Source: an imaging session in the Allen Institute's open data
# One picture in eight lets VIP interneurons wind up

In this patch of mouse primary visual cortex, VIP interneurons spent most of an hour nearly quiet. From time to time many of them rose together, stayed up for several seconds and then fell away. These episodes look like waves of arousal, which is what the cell type is known for. Yet their best predictor was which of eight photographs was being flashed on the screen. One photograph, which pulled clear of the rest after the first 20 minutes, let the cells climb over successive repeats to almost four times their usual level. A single flash of any other photograph typically ended the climb.

The level they reached was about the level they held in front of a blank screen. So the simplest account is that flashed pictures hold these cells down, that each picture does so to a different degree, and that the hold loosens with repetition. This account comes from 18 cells in one mouse, and the inhibition it proposes was not recorded.

## The cells and the experiment

VIP cells, named for the vasoactive intestinal peptide they make, are inhibitory neurons that mainly inhibit other inhibitory neurons. Their chief targets are somatostatin (SST) cells, which inhibit pyramidal cells and also inhibit VIP cells in return. When VIP cells win this contest, pyramidal cells are freed to respond more strongly. Other work shows that running excites VIP cells (Pakan et al., 2016, eLife), and that weak visual stimuli favour VIP cells while strong ones favour SST cells (Millman et al., 2020, eLife). Experience matters too: novel images drive VIP cells, whereas familiar images suppress them and leave them to ramp up between flashes (Garrett et al., 2020, eLife).

The cells here lay 175 µm deep, in layer 2/3 of a six-month-old male, and were imaged with the calcium indicator GCaMP6f. For an hour a photograph appeared for 250 ms every 750 ms, with grey in between. Each was repeated in a series of typically 12 flashes before another replaced it, and licking at the change earned water. In all there were 340 changes and 182 omitted flashes. Five minutes of grey came before and after, and ten showings of a 30-second film ended the session.

The mouse had been trained on other photographs, and this was its third session with these. It hardly did the task. It responded to 4 of 335 scored changes and earned nothing after the twelfth minute. It was wide awake, however, and ran for 76% of the hour. The session therefore shows an active animal viewing recently learned pictures almost without reward.

Activity is given as ΔF/F, the percentage rise of fluorescence above a cell's resting level, averaged over all 18 cells unless stated. "Firing" means activity inferred from the sharp rises in that signal, which misses weak activity and can exaggerate ratios. A trace of screen light reached the detector and confirmed that stimulus and imaging clocks agreed to within one 32 ms frame. That light was subtracted from ΔF/F during the flashes.

## Most of the cells favour the same picture

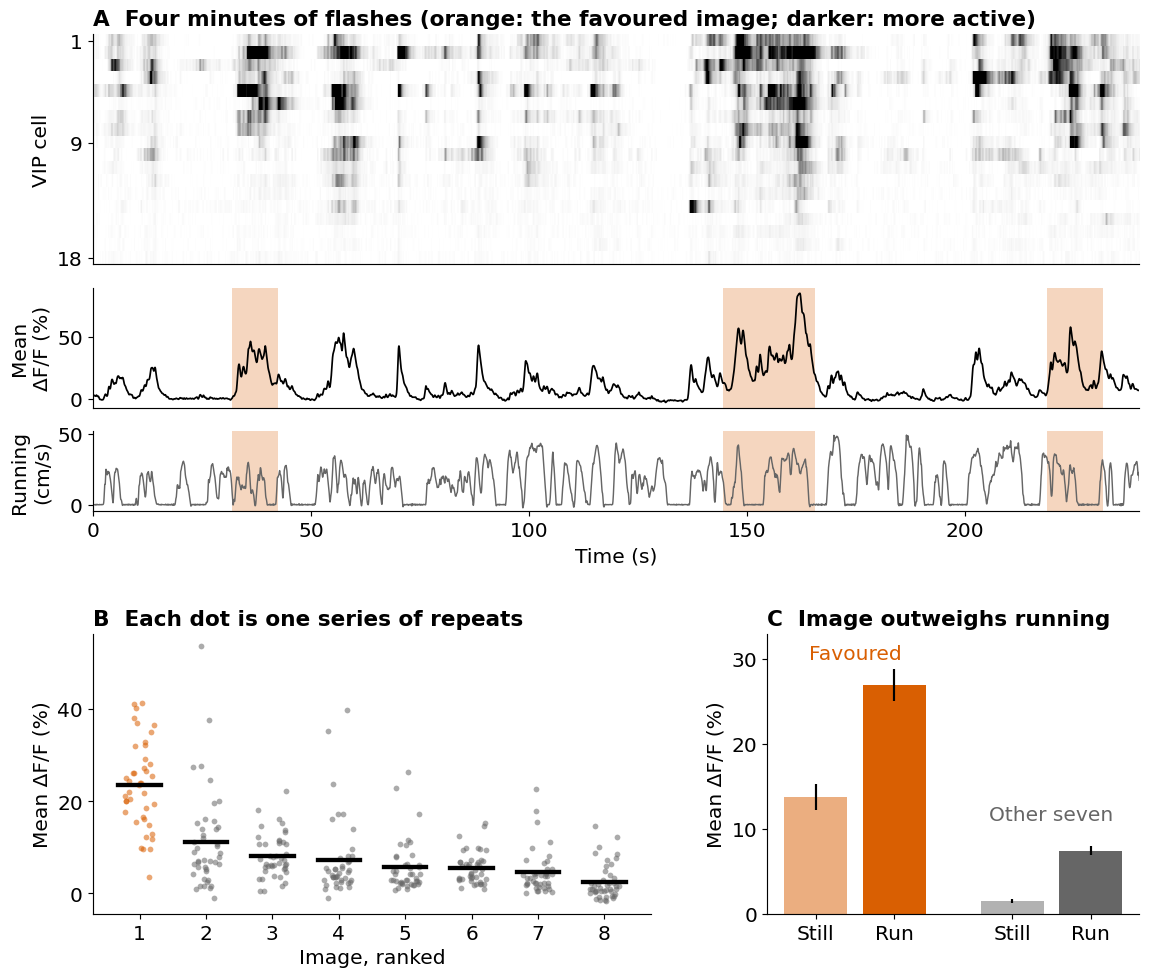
From the fifth flash of a series onward, one photograph held the population at 23.6% ΔF/F. The other seven averaged 6.4%, ranging from 11.2% down to 2.6%. The favoured picture occupied 12% of the hour and accounted for 42% of the firing. It ranked first in both halves of each of 500 random splits of the data, so it is not a lucky pick from eight.

Seventeen of the 18 cells distinguished among the pictures more than shuffled labels would allow. Fifteen were most active with the favoured picture (ten, judged by firing), and 12 were least active with the same lowest-ranked one. Agreement was not complete: one strongly active cell was nearly silenced by a picture that several others ranked second or third. The differences also outlasted each flash. Fluorescence late in a single grey gap identified the picture being repeated 51% of the time in held-out series, against 12.5% by chance. Much of that is lingering calcium, and discounting it left 16 to 33%. Still, even with the favoured picture, firing peaked late in the gap rather than during the flash.

The effect belongs to the cell bodies, where it was about 15 times larger than in the surrounding tissue. Allowing for running, pupil size, gaze, brain motion and time in the session barely changed it, from 17.8 to 17.3 percentage points.

A preference shared by so many neighbours suggests a shared input. SST cells that pool activity over this part of the visual field would serve. My guess is that the favoured photograph has little contrast in the region this patch of cortex sees, and so recruits little SST inhibition. The photographs were not available to check this.

## Running lifts the cells, but the picture matters more

Running had its familiar effect, and all 18 cells were more active during it. With the seven ordinary pictures, the population rose from 1.5% during sustained stillness to 7.4% when the mouse ran. With the favoured picture it rose from 13.8% to 26.9%. A stationary mouse viewing the favoured picture thus had more VIP activity than a running mouse viewing the rest, although only 11 series, mostly late in the hour, supplied such stationary moments.

From the fifth flash onward, picture identity predicted 35% of the flash-to-flash variance in held-out population activity (24% over all flashes). Running predicted 6%, and running together with pupil, gaze, brain motion and elapsed time predicted 10%. Running speed did not differ reliably among the pictures. Pupil size differed by only about 1% either way, and was unremarkable with the favoured one.

Running added about twice as much activity under the favoured picture as under the others. That is expected if an excitatory signal related to movement meets a visual inhibition that keeps most cells below threshold. On this reading, the local content of the scene determines how much of the running signal VIP cells pass on.

## Activity takes seconds to build and one flash to collapse

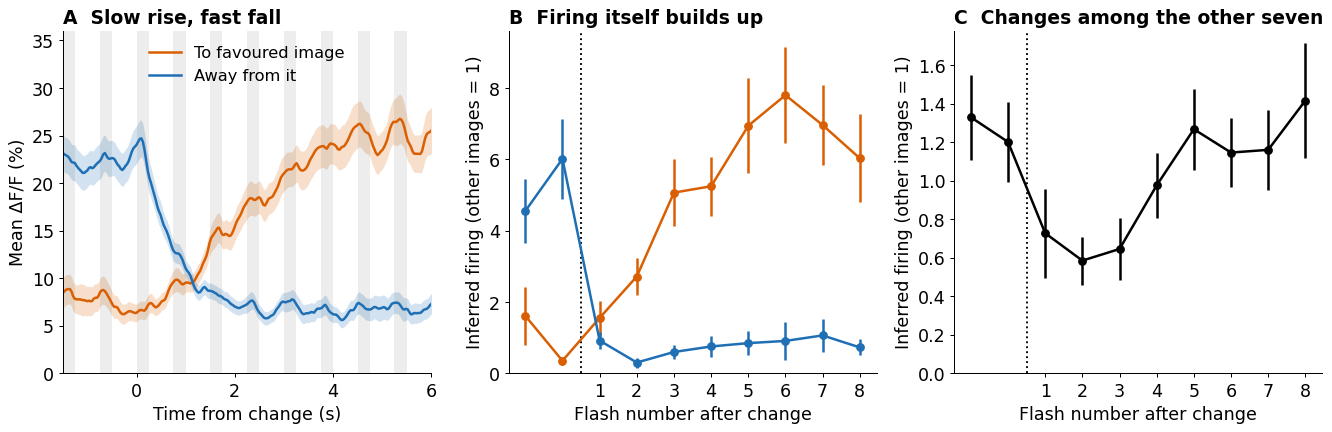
The favoured picture did little when it first appeared. The population took 2.0 s to rise halfway (95% interval 1.7 to 2.5 s) and levelled off around the fifth or sixth flash. It was still at that level beyond the twelfth flash. When another picture took over, fluorescence fell halfway in 0.65 s, and firing dropped by about 85% within the first flash cycle.

A slow indicator can make a constant response appear to grow, but it does not explain the fast fall. Moreover, firing during flashes five to eight was 4.4 times that during the first flash, and it grew in 36 of 42 series. A more cautious estimate, allowing for slow calcium clearance, still gives two- to threefold growth. Growth was at least threefold when only flashes during running were compared. The smooth climb is partly an average: the nine most strongly affected cells typically switched on within about a second, but anywhere from 1 to 5 s into a series and in no reliable order.

Many visual neurons respond less as a stimulus repeats, and these did the opposite. Heintz et al. (2022, Nature Communications) found that during sustained high-contrast stimulation VIP cells mostly sensitise and SST cells mostly depress, both over several seconds. The same pairing could operate here. Inhibition evoked by the repeated picture would weaken, VIP cells would begin to fire, and their firing would suppress SST cells further. A different picture would arrive through unadapted inputs and restore inhibition at once.

## Most changes of picture quiet the cells

Across all 340 changes, firing in the next 1.5 s was about half that in the preceding 1.5 s, and 16 of the 18 cells lost activity significantly. About two thirds of that loss came from leaving the favoured picture, and changing to it doubled firing instead. But the dip also followed the 256 changes among the other seven: firing fell by 48% and recovered by the fifth flash, about 3 s later. At comparable moments without a change, activity held steady.

The mouse apparently noticed the changes, even though it did not lick. When running, it slowed by 8.4 cm/s after a change, compared with 4.0 cm/s after an ordinary repeat. Slowing may contribute to the dip but is unlikely to be the whole cause. On 78 changes through which the mouse kept running fast, firing still fell by 59%. The drop in fluorescence on those trials was smaller and statistically marginal.

By the third session, then, these pictures acted on VIP cells as familiar pictures do in other work, and the drive reported for novel pictures was not evident. The probable cause of the dip is the same as for the collapse above: a fresh picture evokes a stronger cortical response, and with it stronger inhibition. One session cannot separate the effect of familiarity from that of the mouse's disengagement.

## An omitted flash reveals an ordered, picture-dependent recovery

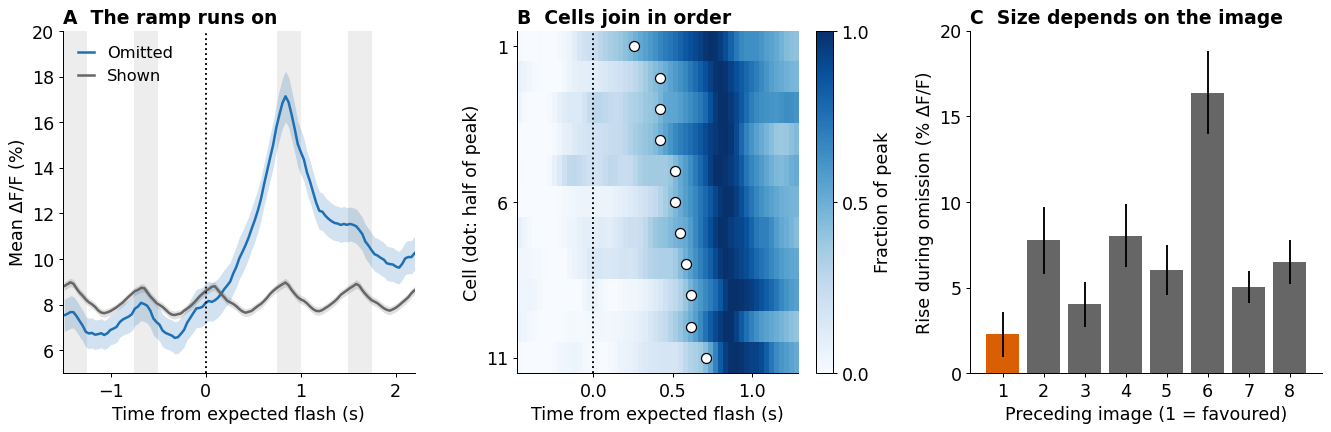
In ordinary gaps, activity began to rise about 250 ms before the next flash, which then cut it off. When the flash was omitted, the rise continued and steepened. It added 7.6 percentage points on average and peaked about 90 ms after the following picture finally appeared. Seventeen cells took part. Running speed and pupil size did not change over this interval, and the rise was similar in the 14 stationary omissions and the 105 running ones.

The cells joined in a repeatable order. The 11 strongest responders reached half of their peak between 0.26 and 0.71 s after the flash was due, and the order held across separate halves of the trials (rank correlation 0.71). The earliest cells were those that ramped most in ordinary gaps (rank correlation −0.87 between ramp size and delay). The latest showed almost no ramp in ordinary gaps. Such a cell looks like a dedicated omission detector, but it may simply need more than 500 ms to recover from a picture.

The size of the rise depended on which picture had been repeating, more than in shuffled data (p < 0.001). After the favoured picture, when the cells were already high, an omission added only 2.3 points. After the sixth-ranked picture it added 16.4 points, against 5.9 for all the others together. That picture gave the largest rise in both halves of the hour. Low activity beforehand does not fully explain this, since the lowest-ranked picture was followed by an ordinary rise. Pictures may differ separately in how deeply they suppress the cells and in how quickly they let go.

This differs from the description of VIP omission activity, with familiar pictures, as a surprise signal carrying no information about the missing one (Najafi et al., 2025, iScience). It fits electrical recordings in which visual cortical neurons ramp straight through the moment of omission, as an after-effect of the last image (Nitzan and Buzsáki, 2025, Science Advances). An added contribution from expectation remains possible, because the rhythm of the flashes was never varied.

## When the flashes stop, the cells are released

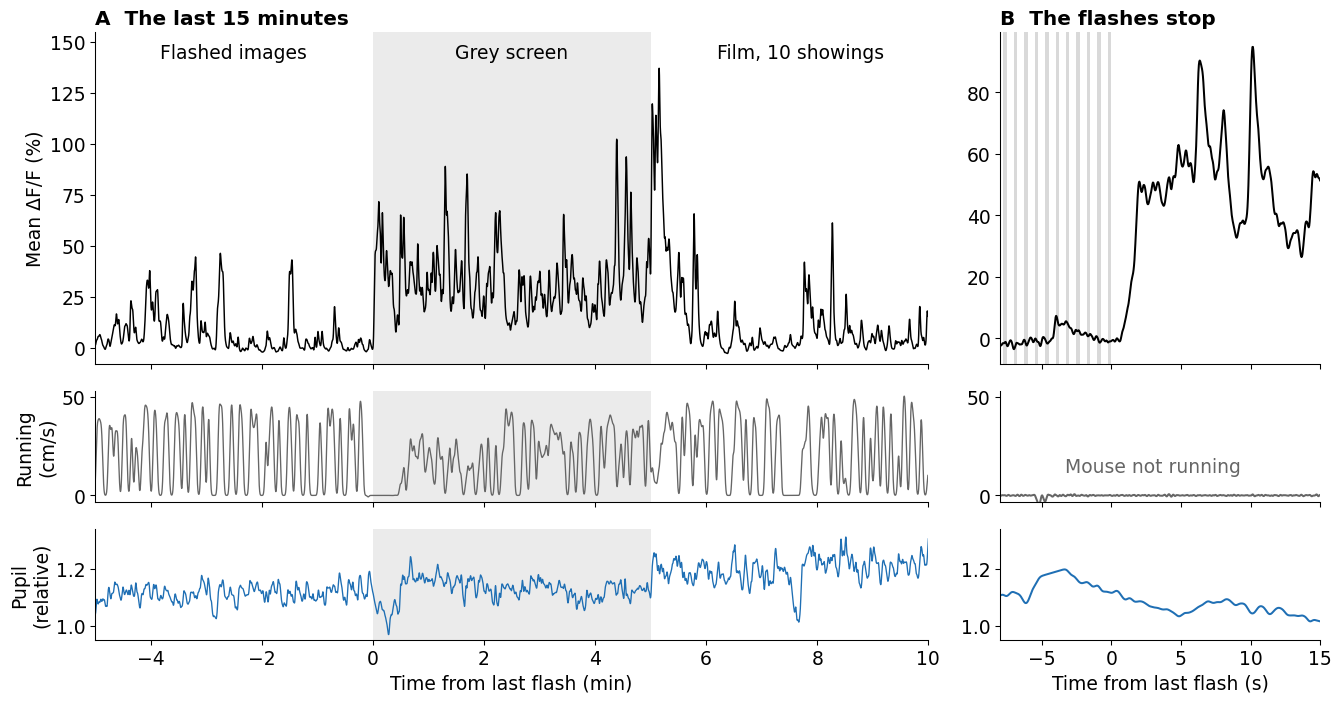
The end of the hour was in effect an omission that lasted five minutes. The population began to rise about a second after the last picture and reached half of its new level by 1.7 s. It went from 1% during the final series, which happened to be the most suppressive picture, to 55% from 2 to 12 s afterwards. The mouse was not running, and its pupil was narrowing. It was licking, but it had begun to lick before the flashes stopped.

Activity then stayed high, between 27% and 38% in every minute of grey. It averaged 33%, against 7% in the last five minutes of flashes, and all 18 cells increased. A brief surprise would hardly last so long, whereas the removal of inhibition would. The contrast was weaker at the start of the session: 14% during the opening grey and 9% in the first five minutes of flashes, with 12 cells higher on grey. Nearly all the difference between the two greys came from seven cells that brightened over the hour, probably as the focus drifted.

These levels put the favoured picture in perspective. In the first ten minutes it held the population at 16%, close to the 14% of the opening grey. In the last ten it held it at 31%, close to the 33% of the closing grey. On average, the favoured picture mostly spares the cells.

Two observations limit this reading. Individual cells reached between one tenth and over twice their grey-screen level under the favoured picture, so it probably excites some and still suppresses others. Also, running did not raise activity during the closing grey (35% when still, 28% when running), so grey and the favoured picture were not equivalent states.

## The first seconds of a film drive the cells hardest

Visual stimulation did not always suppress these cells. When the film began, the population climbed within about half a second and averaged 105% over the first ten seconds, or 81% without one exceptionally active cell. This was its strongest sustained activity; no ten seconds among the photographs exceeded 47%. Two cells that had averaged only 2% through the hour reached 70% and 94%.

The same footage never did this again. Activity averaged 66% over the first showing, 20% over the second and 6% over the remaining eight. Seventeen cells were most active in the first showing. The pupil widened by about 10% at film onset but stayed wide as the cells fell quiet, and the mouse slowed from 23 to 10 cm/s during the surge.

Switching from one known photograph to another thus usually quieted the cells, while switching to a different kind of stimulus excited them strongly. A plausible source is a brief neuromodulatory or top-down signal, reaching cells already freed by five minutes of grey. Inhibition driven by the film would then regain control. This is a guess from one event, and the film was probably not new to the mouse, since the protocol shows it at the end of imaging sessions.

## The preference sharpens over the hour

The favoured picture gave 2.1 times the activity of the others in the first 20 minutes and 4.5 times in the last 20. Eight cells ranked it first in the first half-hour, and 15 in the second. The runner-up matched it for the first 20 minutes (17% against 16%) and then fell behind. The omission rise grew as well, from 4.1 to 11.6 points.

Some of this growth is probably optical. The resting brightness of individual cells changed by −31% to +51%, as expected if the focal plane drifted. The omission rise grew sevenfold in the seven cells that brightened, but only 1.4-fold, and not reliably, in the eleven that dimmed. It should not be taken as evidence of learning.

The sharper preference is harder to dismiss, because the ratio at least doubled in both groups of cells. The favoured picture stayed near the grey-screen level, while the others sank from about half of that level to a fifth. Their hold may have tightened with familiarity. The cause could also be a changing animal, since the pupil widened by 19% and running slowed over the hour.

## What this suggests about the circuit

In this mouse, VIP activity depended on what the local cortex was being shown, how many times it had just been shown it, and how long ago the last flash was. Running scaled the result. One process could account for the slow build-up, the dip at changes, the omission ramp and the release on grey: picture-specific inhibition that arrives quickly, fades over about a second and weakens with repetition. The film response probably needs a separate source of excitation.

If these cells disinhibit their neighbours as VIP cells do elsewhere, they would raise cortical gain where input has been weak and unchanging for a few seconds, and withdraw that help as soon as the picture changes. The account makes a direct prediction. SST cells in the same patch should respond least to the favoured picture, fade over its first five flashes and fire strongly to whichever picture replaces it.

